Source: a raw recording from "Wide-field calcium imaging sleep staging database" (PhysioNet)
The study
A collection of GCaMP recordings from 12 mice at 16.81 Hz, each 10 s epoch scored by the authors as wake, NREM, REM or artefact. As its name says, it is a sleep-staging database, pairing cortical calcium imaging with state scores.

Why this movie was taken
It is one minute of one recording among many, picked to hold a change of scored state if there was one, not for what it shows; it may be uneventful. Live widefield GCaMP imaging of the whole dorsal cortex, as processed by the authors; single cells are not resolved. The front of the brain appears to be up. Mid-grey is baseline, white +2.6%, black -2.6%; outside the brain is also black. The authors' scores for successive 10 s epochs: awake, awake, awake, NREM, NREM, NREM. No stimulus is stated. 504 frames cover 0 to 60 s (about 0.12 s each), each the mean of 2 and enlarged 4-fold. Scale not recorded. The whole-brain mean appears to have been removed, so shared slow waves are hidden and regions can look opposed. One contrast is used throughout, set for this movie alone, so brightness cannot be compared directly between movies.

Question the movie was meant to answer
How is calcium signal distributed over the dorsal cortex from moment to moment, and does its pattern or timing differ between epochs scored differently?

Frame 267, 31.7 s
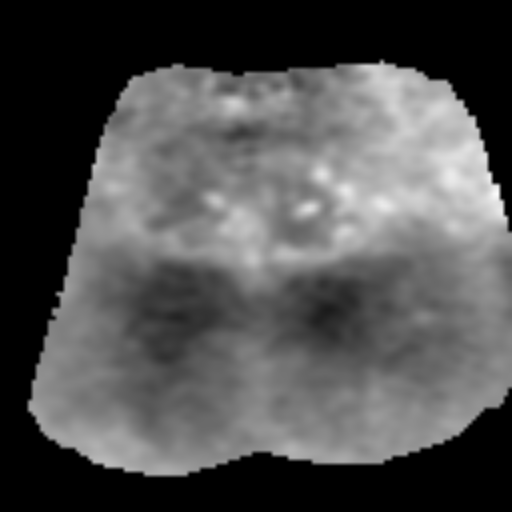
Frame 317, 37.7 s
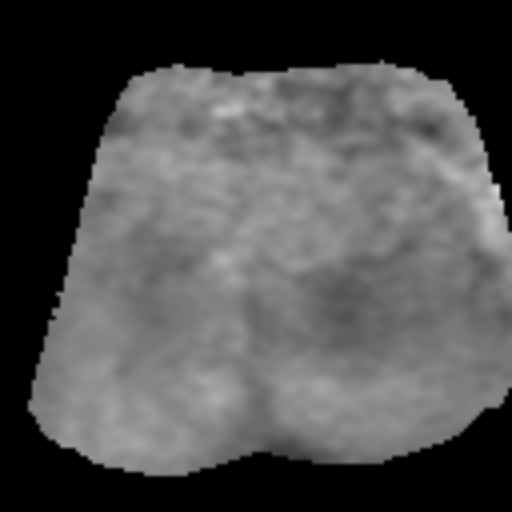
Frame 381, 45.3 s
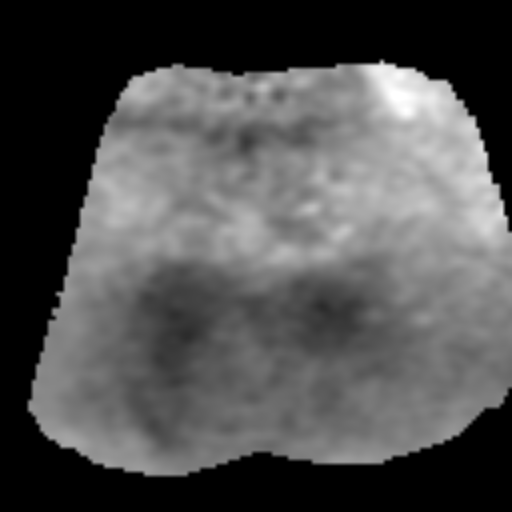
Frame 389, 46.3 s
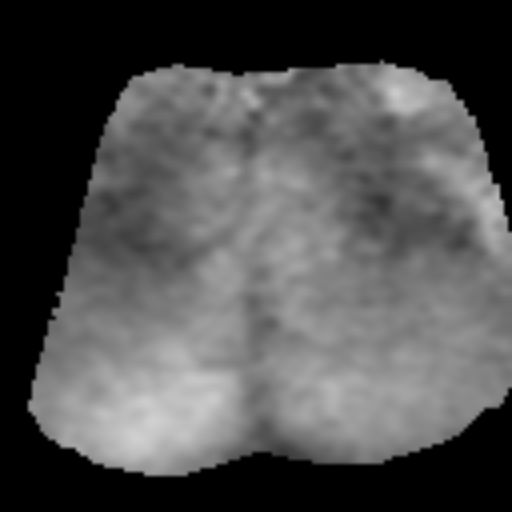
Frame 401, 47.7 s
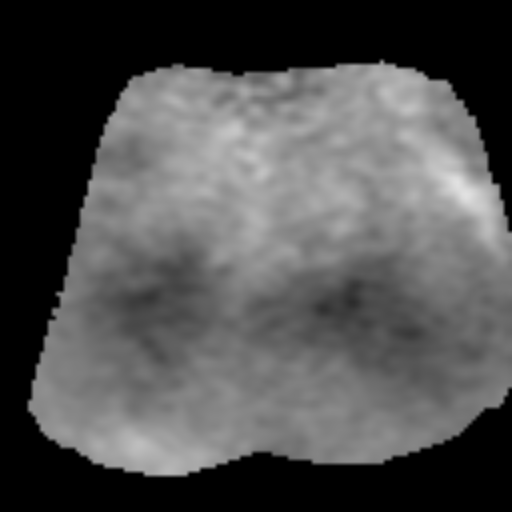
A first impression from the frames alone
Two NREM episodes in which lateral sensorimotor quiet follows deep posterior quiet by about a second. Deep parietal or posterior lows at 37.2 and 45.5 s are followed at about 38.4 and 46.3 to 46.5 s by bilateral lateral sensorimotor lows with parietal or visual cortex raised. After the second, quiet returns to parietal cortex by 47.7 to 48.2 s, through right lateral parietal cortex. The diffuse bilateral borders and speed favour neural change. Inference: a local or travelling slow wave, or two areas falling silent in turn. Travelling slow waves are established in other mouse work, but two cases do not fix an order.

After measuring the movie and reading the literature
Front and back cortex mirror each other
Twice in one sleeping half-minute of one mouse, the back of the cortex and then its front sides turned dark about a second apart, but the swings largely mirror each other in footage whose overall average had been subtracted, so the file cannot show that one area fell silent after the other.

Which area went quiet first cannot be settled from this file: the tests that would decide it, restored brain mean and simultaneous EEG, cannot be run. What is seen is narrower. In the sleeping half-minute of one mouse, twice, the back of the cortex turned dark and about a second later the lateral sensorimotor cortex on both sides turned dark while the back brightened.

The pixels confirm 2 of 2 events. Parietal cortex reached -1.1 to -1.5% at 37.1 s and about -1.1% at 45.3 s; lateral sensorimotor cortex reached -0.8 to -1.0% at 38.3 and 46.2-46.5 s. Left and right agree, fine-scale variation barely rises, and these are the only two excursions beyond 3 robust SD on the main NREM pattern.

The average over the brain is flat, so a region is only above or below the others. Parietal and lateral sensorimotor signals are opposed in NREM at r -0.78 with almost no lag, -0.60 without the events, and -0.70 when scored awake. A pattern learned outside the events explains 86% and 74% of them, against a median 29% for ordinary windows. The delay is therefore probably the time one pattern takes to change sign (about 0.6).

Several measurements go against a simple version of this. Simulated travelling waves look equally opposed after mean removal. Event 2's frontal low is deeper than the parietal signal predicts, and midline motor cortex falls far less than lateral cortex, so uniform subtraction is not the whole cause. Event 1 switches first at the posterior edge; event 2 switches together in 17 of 20 bands. Six of seven anterior lows follow a posterior low against one the other way (p about 0.01, post hoc), but wider windows give 6 against 3 or 4, and the sign-flipped parietal trace alone gives 5 against 2.

None of five other movies repeats the flip. Opposition exceeds chance in 1 of 3 other mice in NREM; one is in phase, and in Ms5 a low passes from front to back. Both awake movies of this mouse show opposition without flips.

The record has no paper text and no dataset paper was found. The closest result opened, PMC5648115, reports anterior-posterior GCaMP anticorrelation after global-signal regression in anaesthetised mice, linked to delta-wave lags of at most 0.06 s either side; PMC5401891 shows slow-wave motifs in both directions. What is left is a natural-NREM example of a known kind, cause and order untested.

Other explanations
1. A true back-to-front travelling slow wave (about 0.2). For: in event 1 the posterior strip switches at 37.26 s and parietal at 37.7-38.0 s; 6 of 7 NREM anterior lows follow a posterior low by 0.6-1.6 s and 1 of 7 is followed by one (phase-randomised p about 0.01, post hoc). Against: in event 2, 17 of 20 row bands switch at 45.8-46.0 s; the asymmetry depends on the window (6 vs 3 at 0.6-2.0 s, 6 vs 4 at 0.3-2.5 s) and the sign-flipped parietal trace alone gives 5 vs 2; the wake half has 6 vs 7; Ms5 shows the opposite direction. Mean removal hides travel, so not excluded.
2. Two areas falling silent in turn (about 0.1). For: event 2 residual and the unequal maps. Against: SM lows coincide with posterior highs; silence is unmeasurable here.
3. Movement, vessel or edge artefact (about 0.1). For: bright right-lateral streak and dark midline in both events. Against: bilateral, broad, no fine-scale rise. No motion record to settle it.

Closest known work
Nearest: PMC5648115 (opened in passages). Same: mouse wide-field GCaMP with global-signal regression; strong anterior-posterior correlation/anticorrelation (abstract; Fig 6A caption), attributed to delta propagation with somatomotor leading and visuoparietal lagging the global signal by up to 0.06 s each (Fig 7B caption). Differs: ketamine/xylazine rather than natural NREM, group averages, 0.4-4 Hz, front-to-back order. Left as new: only single-event examples in natural NREM, in one mouse.
PMC5401891 (opened in passages): voltage-imaged slow-wave motifs in both directions (visual to motor, somatosensory to visual) in mice under barbiturate; differs in state and in showing depolarising waves.
PMC4737658 (opened in passages): human fMRI, front-to-back lag in slow wave sleep; other species and slower signal.
PMC11116703 (not opened): group ICA of mouse wide-field imaging across anaesthesia and wake; topic only.

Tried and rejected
Duplicate frames: no consecutive pair alike. Saturation, fine-scale motion proxy. Row-by-row latency for a common wavefront: partly in event 1, not in event 2. Circular-shift and phase-randomised nulls; the order result did not hold across windows. Simulations of uneven global and travelling waves: order is undecidable after mean removal. PC1-PC2 rotation: none significant. Event-map search in awake Ms10 movies: none; its r of 0.95 on the events themselves is circular, so the left-out PC1 test is the one used. Excursions in other NREM mice checked for order. Earlier wording that each SM low falls within 0.24 s of a parietal high was too broad: 5 of 7.

